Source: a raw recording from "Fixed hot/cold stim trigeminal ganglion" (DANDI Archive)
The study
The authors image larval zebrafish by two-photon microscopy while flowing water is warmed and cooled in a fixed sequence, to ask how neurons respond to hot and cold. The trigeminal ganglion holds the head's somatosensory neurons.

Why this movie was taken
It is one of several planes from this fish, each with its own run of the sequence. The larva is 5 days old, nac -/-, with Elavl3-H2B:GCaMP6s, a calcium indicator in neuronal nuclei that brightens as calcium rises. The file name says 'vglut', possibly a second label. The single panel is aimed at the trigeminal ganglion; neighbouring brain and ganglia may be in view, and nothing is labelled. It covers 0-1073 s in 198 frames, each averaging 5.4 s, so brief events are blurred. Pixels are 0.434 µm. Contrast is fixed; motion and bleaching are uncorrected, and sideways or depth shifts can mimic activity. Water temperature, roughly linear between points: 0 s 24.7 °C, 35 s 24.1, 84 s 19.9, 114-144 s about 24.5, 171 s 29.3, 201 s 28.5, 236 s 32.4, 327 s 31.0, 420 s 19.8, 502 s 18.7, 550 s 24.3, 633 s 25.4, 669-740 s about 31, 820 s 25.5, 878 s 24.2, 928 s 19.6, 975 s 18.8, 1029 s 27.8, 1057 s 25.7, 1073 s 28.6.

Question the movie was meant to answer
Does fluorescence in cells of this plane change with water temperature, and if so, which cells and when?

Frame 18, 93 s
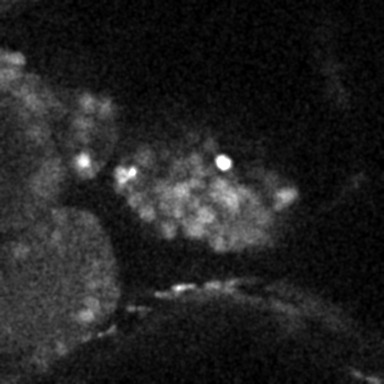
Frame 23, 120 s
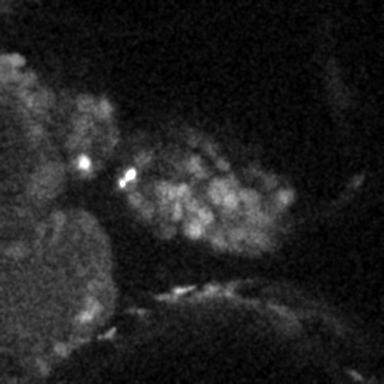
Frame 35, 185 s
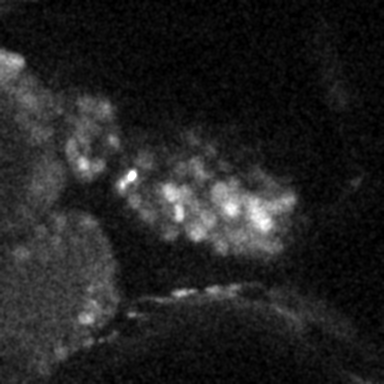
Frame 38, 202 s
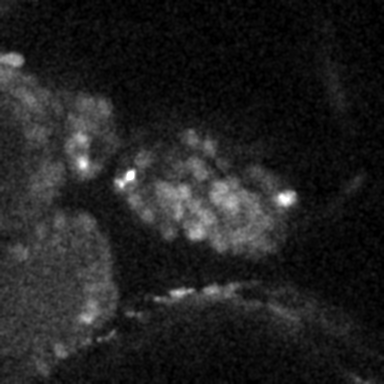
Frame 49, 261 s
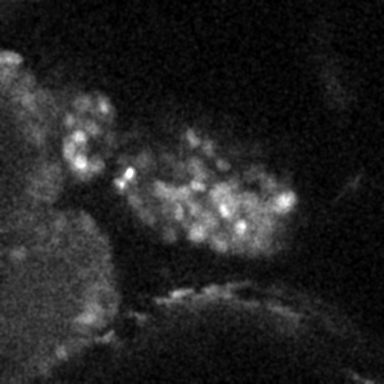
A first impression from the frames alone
One trigeminal neuron brightens in all four coolings, from very different starting temperatures. Seen: the same nucleus, within about 1 µm, brightens at 60-103 s, from 349 s through most of the second cooling, at 773-795 s and at 893-904 s. Onset is near 29-30 °C from warm water and 22-23 °C from about 24 °C, while most neighbours stay level. It is intense near 25 °C while cooling (381 s) but quiet near 24.5 °C after rewarming (120 s, 561 s). Inference: it signals cooling relative to recent temperature, through adapting endings, rather than a fixed cold threshold. How cold is encoded in larval zebrafish trigeminal neurons is less settled than heat.

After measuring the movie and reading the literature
Fish head neuron signals cooling, not coldness
In one young zebrafish, a sensory nerve cell of the head brightens in four of four coolings, from about 31 °C and from about 24 °C, and is mostly dim when the water holds steady or warms; four such cells were found among 343 measured spots, in two of three fish.

The decisive experiment, equal cooling ramps from several baselines at several rates, is not in this dataset, and no calcium-independent label is available. Adapting endings, the mechanism the first reader inferred, therefore stay untested.

What is seen: one trigeminal nucleus brightens in 4 of 4 coolings, within about a pixel of the same place. Half-rise comes at 21.3, 28.0, 29.3 and 22.0 °C, after drops of 2.0 to 3.3 °C. At 22.5-26.5 °C it is 0.12 when steady and 0.09 when warming, once the decay of the first response is left out. During cooling it is 0.87 in the second ramp but only 0.24 in the third and 0.18 in the first and fourth, so this contrast rests mainly on one ramp.

Against a clean reading: 16 of 69 active frames fall outside the coolings, including a burst on the 31 °C plateau; the second response begins gently before the fast ramp; the third fades while cooling continues.

Could processing have made it? Each frame averages 5.4 s, which blurs bursts but cannot make rises lasting tens of seconds in one nucleus. Saturation clips peaks; leaving those frames out keeps the result. Drift does not explain it: focus-matched frames are bright (0.84) or dim (0.12). The movie is the whole recording, not an excerpt.

With parameters chosen without the tested block, cooling rate explains 52 % and an adapting baseline 52 %, while cold thresholds explain 1-10 %. Rate beats threshold in all four cells that pass, but the adapting model fails in one of them, and in another unless saturated frames are dropped. Sensitivity to falling temperature is thus supported; adaptation is not established.

Four of 343 regions pass both the four-cooling screen and r>0.7 with cooling; none do in any of 31 time-shifted versions. They lie in three planes of this fish, which may share cells, and in fish 81. None pass in same-fish plane 4 or in fish 47, so two of three animals. Passing cells differ: one in plane 0 barely responds to the third cooling and fits cooling combined with coldness better.

The nearest paper opened, PMC4591370, describes mouse corneal cold endings as detectors of temperature change that adapt and fall silent on rewarming; PMC5492152 has a dynamic cold fibre in mouse skin. What is left is the larval zebrafish ganglion case. I did not find the paper behind this dataset, which may report it. The finding is real, sensible and of a known kind.

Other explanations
1. Fixed cold threshold: about 4 %. Predicts silence at 28-29 °C and sustained signal near 19 °C. The cell is at half-rise at 28.0 and 29.3 °C and falls to 0.25 at 440-470 s; nested fit 0.01-0.10. For: the two strongest brief peaks in C4 are at 22 and 19 °C.
2. Focus or sideways drift tied to temperature: about 3 %. The y-shift follows temperature (r=-0.42) but hardly the cell (0.09); focus-matched frames can be bright or dim.
3. Direct temperature effect on the indicator: about 1 %. Would be shared by all nuclei and follow absolute temperature; it does not.
4. Spontaneous bursts coinciding with coolings: about 5 % as the whole explanation. Against: 4 of 343 regions pass both tests, 0 in any of 31 shifts. For: 16 of 69 active frames are off-cooling, so some spontaneous activity is likely added; nucleus (181,198) shows how bursts can pass the simple screen (r=0.29).
5. Flow, touch or movement linked to cooling: about 7 %. Flow and behaviour are not in the movie, so this is not testable.
6. Rate detector against adapting baseline: inside the main account, undecided for the main cell (0.52 against 0.52).

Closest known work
Nearest opened: PMC4591370 (passages), a model with recordings of mouse corneal cold nerve endings. It states that such endings detect temperature changes rather than temperature itself, burst on cooling, fall silent on rewarming and adapt through TRPM8 desensitisation. Same: response to cooling, silence on rewarming. Differs: mouse cornea, spikes, -0.6 to -1.2 °C/s. Left as new: single nuclei in larval zebrafish trigeminal ganglion, at about -0.1 °C/s, from two starting temperatures.
PMC5492152 (opened, passages): mouse skin cold fibres, including a dynamic type with only 23 % static response and threshold near 30-32 °C. Same: phasic, starts warm. Differs: mouse skin.
PMC9408333 (opened, passages): zebrafish gluk2 knockout; says fish rely on trigeminal and dorsal root thermal receptors. No single-cell recording in the passages read.
PMC4558426 (not opened; abstract opening): ant antenna, two cold-sensitive neurons coding different thermal parameters. Differs: insect.
From memory only, not read: earlier larval zebrafish heat studies with trigeminal cells rising or falling with heat.

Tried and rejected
First registration script failed on a library argument; replaced. Fixed-threshold, step-threshold and warming models rejected. Adapting baseline as the better model: not upheld; it equals rate in the main cell and fails in plane 0 and, with saturated frames, in fish 81, although it beats rate in plane 0 nucleus (149,211), 0.73 against 0.54. That nucleus has r=0.87 with cooling but is not in the four-cooling screen list. A rate-times-cold model was worse for the main cell (0.53 against 0.62) and better for plane 0 (160,276), 0.79. A stereotyped edge position was dropped: edge-distance percentiles 0.19-0.48. Nuclei (181,198), (196,284), and plane 2 (153,204) and (201,282) rejected as clean cooling cells because of activity at other times. Drift and focus rejected.

